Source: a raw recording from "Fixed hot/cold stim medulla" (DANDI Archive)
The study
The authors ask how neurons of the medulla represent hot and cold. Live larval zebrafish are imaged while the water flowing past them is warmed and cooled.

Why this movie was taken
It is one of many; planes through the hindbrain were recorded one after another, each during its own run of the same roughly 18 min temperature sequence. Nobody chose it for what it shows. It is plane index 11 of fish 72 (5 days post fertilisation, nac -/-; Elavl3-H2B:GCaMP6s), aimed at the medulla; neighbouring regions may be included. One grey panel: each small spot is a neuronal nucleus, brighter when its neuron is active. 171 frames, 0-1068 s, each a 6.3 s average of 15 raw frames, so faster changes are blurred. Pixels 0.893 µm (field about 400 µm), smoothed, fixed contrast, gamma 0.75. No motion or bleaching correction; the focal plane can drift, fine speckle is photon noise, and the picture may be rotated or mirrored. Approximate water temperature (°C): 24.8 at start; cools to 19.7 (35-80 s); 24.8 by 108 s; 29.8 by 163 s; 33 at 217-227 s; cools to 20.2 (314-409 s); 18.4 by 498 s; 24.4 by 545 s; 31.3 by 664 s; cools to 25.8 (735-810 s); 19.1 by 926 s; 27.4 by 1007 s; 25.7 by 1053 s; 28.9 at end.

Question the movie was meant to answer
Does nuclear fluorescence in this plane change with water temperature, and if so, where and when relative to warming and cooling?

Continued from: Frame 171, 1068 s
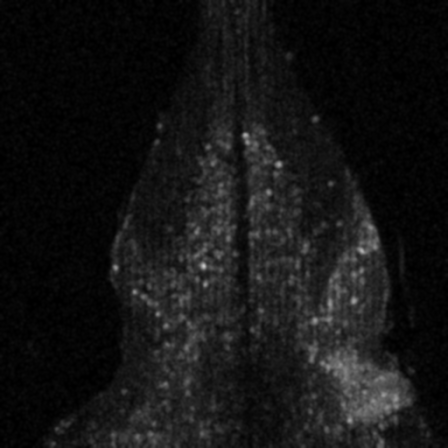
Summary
Nuclear GCaMP6s reports recent spiking in hindbrain neurons that could receive temperature signals relayed from trigeminal neurons, together with motor or arousal drive. Three coolings below about 25 °C each raised signal on both sides, in the medial columns, rostral groups, lateral group and dense rostrolateral cluster, by about 60% at 75 s, twofold at 415 s and 70% at 924 s over the preceding warmer level. Signal partly subsided when fast cooling ended while the water stayed cold (415-490 and 924-955 s), then fell to near baseline around each rewarming (82-107, 509-521, 980-1011 s). Warming recruited few cells, apart from bright medial columns near the 33 °C peak at 220 s, largely gone by 226 s. A similar flash at 528 s, near 22 °C, came with a tissue jump. The dense cluster burst intermittently (188, 653-672, 766, 1030-1049 s). The tissue shifted by up to several micrometres, especially during rewarming and warming, so depth changed too, through the mount, swimming or both.

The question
Yes for the population, less surely for single cells. Fluorescence rose during cooling, strongly only as the water approached and passed its starting temperature, and fell within about 10-25 s of rewarming, while the water was still only 20-22 °C. Depth is unlikely to explain this overall: whole regions brightened together and dimmed with much of their nuclear pattern intact, and three other planes of this fish, at other depths, and one plane of another fish brightened during the same coolings. The response was largest at the end of fast cooling and adapted, but about 30-40% remained above the warm level late in both long cold periods. It therefore mixes sensitivity to falling temperature with sustained cold. No sustained population response to heat was clear here, although two other planes of this fish contain paired rows of nuclei bright in both hot periods. Depth changes, especially at 88, 220-226, 528 and 986-1005 s, and possible swimming limit assignment of single cells and latencies.

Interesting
1. The dense cluster fires intermittent group bursts during warming (653-660 s), near-steady heat (188 s) and cooling (766, 1030 s). This could be swim- or arousal-related input, perhaps to cerebellum. I am fairly confident of the bursts, much less of their cause or the region. Simultaneous tail recording, volumetric imaging and atlas registration would test both.

2. A lateral nucleus near the dense cluster is very bright in all three coolings, stays bright through cold plateaus, and dims near 21-22 °C in all three rewarmings. It may receive persistent cold-related input. Confidence is moderate, since focus changed at each fade and it lit up by 25 s, before the first cooling. Repeated, randomised steps with a calcium-insensitive nuclear marker would separate calcium from depth.

3. Many nuclei in both medial columns, especially caudally, appear bright at 220 s near peak heat. They may be premotor neurons recruited by heat-evoked swimming. Confidence is low, because they vanish within one frame and a similar flash at 528 s accompanied movement in cool water. Fast volumetric imaging with motor-nerve recording in paralysed fish would test it.

